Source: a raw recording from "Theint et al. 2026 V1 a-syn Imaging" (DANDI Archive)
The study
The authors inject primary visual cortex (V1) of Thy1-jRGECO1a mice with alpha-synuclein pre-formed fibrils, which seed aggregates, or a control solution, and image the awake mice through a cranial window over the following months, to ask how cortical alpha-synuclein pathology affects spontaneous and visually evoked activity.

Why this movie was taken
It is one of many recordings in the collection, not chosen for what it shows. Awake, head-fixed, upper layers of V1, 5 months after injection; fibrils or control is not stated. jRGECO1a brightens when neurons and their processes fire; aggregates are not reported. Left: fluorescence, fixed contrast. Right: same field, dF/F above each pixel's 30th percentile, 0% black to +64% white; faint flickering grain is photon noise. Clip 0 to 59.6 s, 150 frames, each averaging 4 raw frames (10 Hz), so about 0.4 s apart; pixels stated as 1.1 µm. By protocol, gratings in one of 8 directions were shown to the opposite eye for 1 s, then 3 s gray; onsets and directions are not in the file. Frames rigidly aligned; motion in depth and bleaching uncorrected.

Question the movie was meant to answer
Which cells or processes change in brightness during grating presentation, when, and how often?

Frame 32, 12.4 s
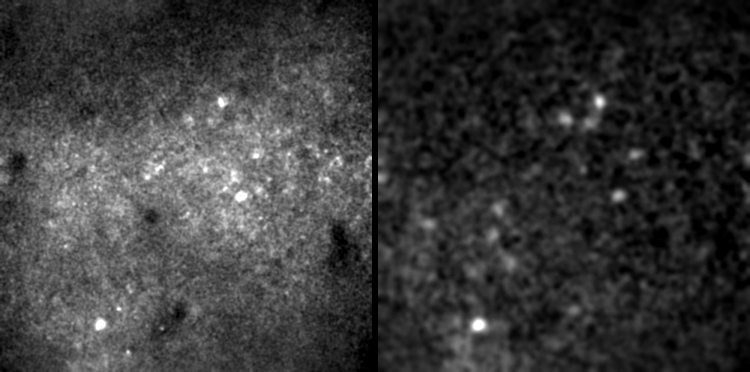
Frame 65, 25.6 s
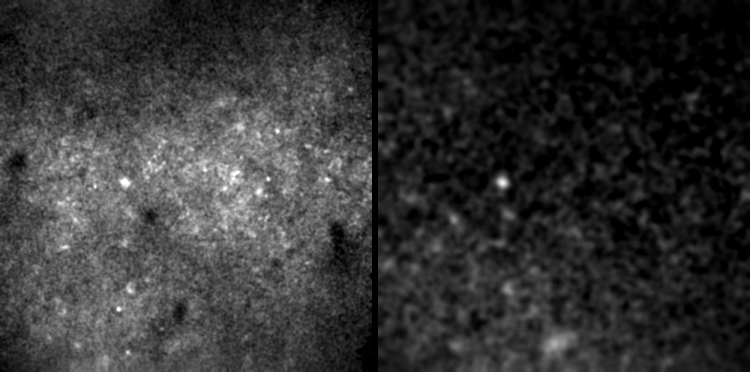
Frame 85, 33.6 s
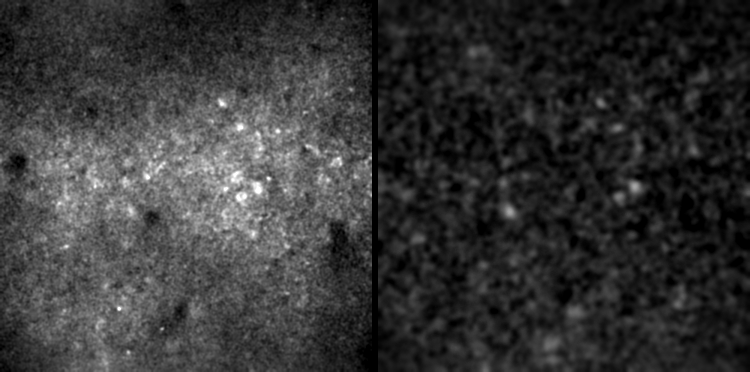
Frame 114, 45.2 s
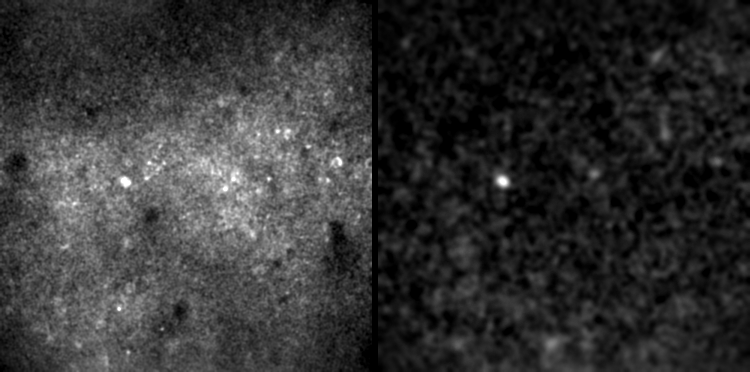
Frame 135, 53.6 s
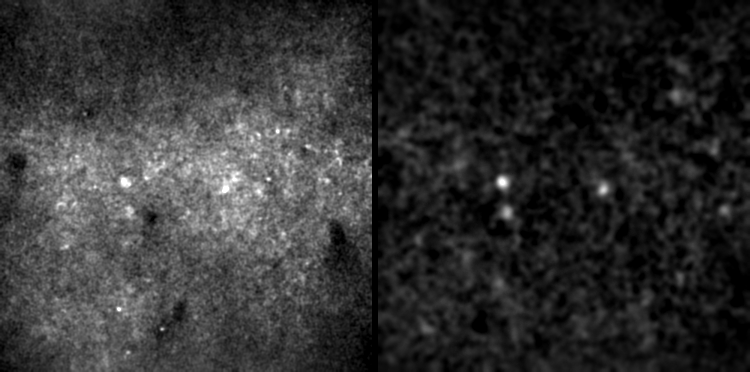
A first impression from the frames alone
Response pattern seems to repeat after 32 s (8 trials), so the 'broadly tuned' soma may have a null direction in a fixed grating sequence. Seen: the only two of 15 neuropil cycles that the left-of-centre soma answers weakly or barely (5.6 and 37.2-37.6 s) are about 32 s apart. The bright neuropil patch at the bottom of the field is prominent at 13.6, 25.6, 45.6 and 57.6 s, which forms two 32 s pairs (13.6/45.6 and 25.6/57.6). Two of the soma's extra events (27.2 and 59.6 s) are also about 32 s apart. Protocol: 8 directions x 4 s = 32 s. Inference: if directions run in a fixed order, each trial is compared here with the same direction one cycle later. The soma then fails at one direction and the bottom neuropil prefers two. This would recover tuning without stimulus logs and revises my earlier reading of broad tuning. Caveats: two failures among 15 cycles fall exactly 8 apart by chance about 1 time in 15, the clip holds under two cycles, and some pairs do not match (soma alone at 10.0 s, whole column at 42.4 s).

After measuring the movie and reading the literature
Does the grating sequence repeat every 32 s?
One neuron's two weakest responses and one patch's brightest moments do fall 32 seconds apart, but the field as a whole shows no detectable 32-second repeat; of five recordings with gratings, only one, from another mouse, clearly repeats (every 16 and 32 seconds), which suggests a fixed grating order in that recording.

Eight gratings shown in a fixed cycle, one every 4 s, should make visual cortex repeat itself every 32 s. The first reader inferred such a cycle, and from it a null direction for one neuron.

The decisive test, the stimulus log, is not available, and the best substitute went against the claim in this movie. Across 80 active spots, responses eight gratings apart are no more alike than chance (p = 0.64 over ten onset phases; 5 of 80 spots pass p<.05, 4 expected). This is not for lack of structure: left and right halves of the field share trial-to-trial patterns (p = 0.004). The test finds a cycle in 81% of simulations if direction explains 15% of variance, but in 54% at 10%, so a weakly tuned field could hide one.

The coincidences themselves are real. The soma is clearly weak in 2 of 15 presentations, at 5.2 and 37.2 s, exactly eight apart. The four strongest trial peaks of the bottom patch, relative to its surround, form two 32-s pairs; its uncorrected response does not repeat (r = -0.23). Both regions were picked by eye; the soma's lag-8 correlation has p = 0.08, and some lag would match it 43% of the time.

One of five grating movies does repeat. In mouse 899, patterns recur after four gratings (p = 0.0003 over all onsets and lags) and eight (p = 0.01), in 22 of 80 spots at p<.05, and survive removal of movement and brightness. They are dissimilar at two and six. That is seen; that the gratings stepped by about 45 degrees is inferred. The other four grating movies and the black-screen movie show no significant repeat.

Processing is an unlikely source of the 899 repeat: averaging four raw frames, aligning and fixed scaling contain no 16-s period, shifts and brightness do not recur at 16 s, and the same processing leaves the black-screen movie flat. My local normalisation and ROI choice by variance were the same for all movies. Excerpting does matter: a 60-s clip of a 150-s recording gives seven pairs at lag 8, few enough for the soma and patch coincidences to arise by chance.

My reading: a fixed order is likely in that one recording of mouse 899 and about as likely as not here; the soma's null direction is unproven, at 20-25%. The nearest paper I opened already shows direction-tuned responses in this mouse line (PMC6181368), and another uses randomised order (PMC6448874). Nothing biological is left as new. The source paper could not be opened and may state the order.

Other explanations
Chance coincidence in regions and events chosen by eye: about 45% for the soma pair. For: 1 in 15 for the pair, 43% that some lag does as well, null population. Against: soma and patch agree on the lag expected beforehand.
Randomised order (for instance within blocks of 8): about 50% for this movie. For: null lag 8 and lag 4 despite shared trial structure; power for an orientation repeat was 96% at 10% of variance; random order is used elsewhere. Against: mouse 899 repeats, so order would have to differ between recordings.
State or depth motion making two weak trials: about 15%. For: frame mean wanders 97-125, and the left/right shared structure could be state. Against: the failures remain after division by frame mean and annulus subtraction.
Fixed order hidden by weak tuning: not excluded; power only 21% at 5% of variance.
For mouse 899, movement or brightness cycling: tested and not supported. An unlogged rhythm of the animal locked to every fourth grating: not testable, unlikely because ROIs peak at different phases.

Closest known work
Nearest opened: PMC6181368. Same: Thy1-jRGECO1a mice, V1, gratings in 8 directions, tuned responses in subsets of cells. Differs: anesthetized mice, directions known, no order inferred from activity. Left as new: nothing biological; only the inference that one unlogged recording (mouse 899) used a repeating order.
PMC6448874 (opened): two-photon V1 gratings in random order within each repetition; the design rival.
PMC11052719 (opened for keywords only): two-photon imaging after cortical alpha-synuclein overexpression; no match for gratings.
PMC8397766 (not opened; abstract): V1 grating responses stable across sessions.
PMC10849505 (not opened; abstract): V1 layer 2/3 during sequence learning.
Two searches for recovering unlogged grating order showed nothing doing this in titles and openings; that is a limited search.

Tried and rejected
Lag correlation in this movie with all 80 and the top 25 ROIs, ten onset phases, window and baseline variants and coarse patches, motion regressed out (lag 8 z 0.6 and 1.2): no repeat.
Continuous-lag analysis without high-pass: dominated by slow drift and missed 899, so not used as evidence of absence.
High-passed analysis: Stouffer z 2.3 at lag 8 for four movies without 899. Not relied on: the filter drives lag 1 to about -5 to -6 and lifts other lags, and in this movie lag 8 (0.9) is no higher than lags 2-7.
The weak lean of mouse 627 at 3 months (median z 1.19, range -0.9 to 2.8) does not survive the onset correction (p 0.16), so I no longer count it.
Matching directions between mouse 627's two 5-month movies was not tried: different fields. Tuning curves not fitted: at most two repeats.

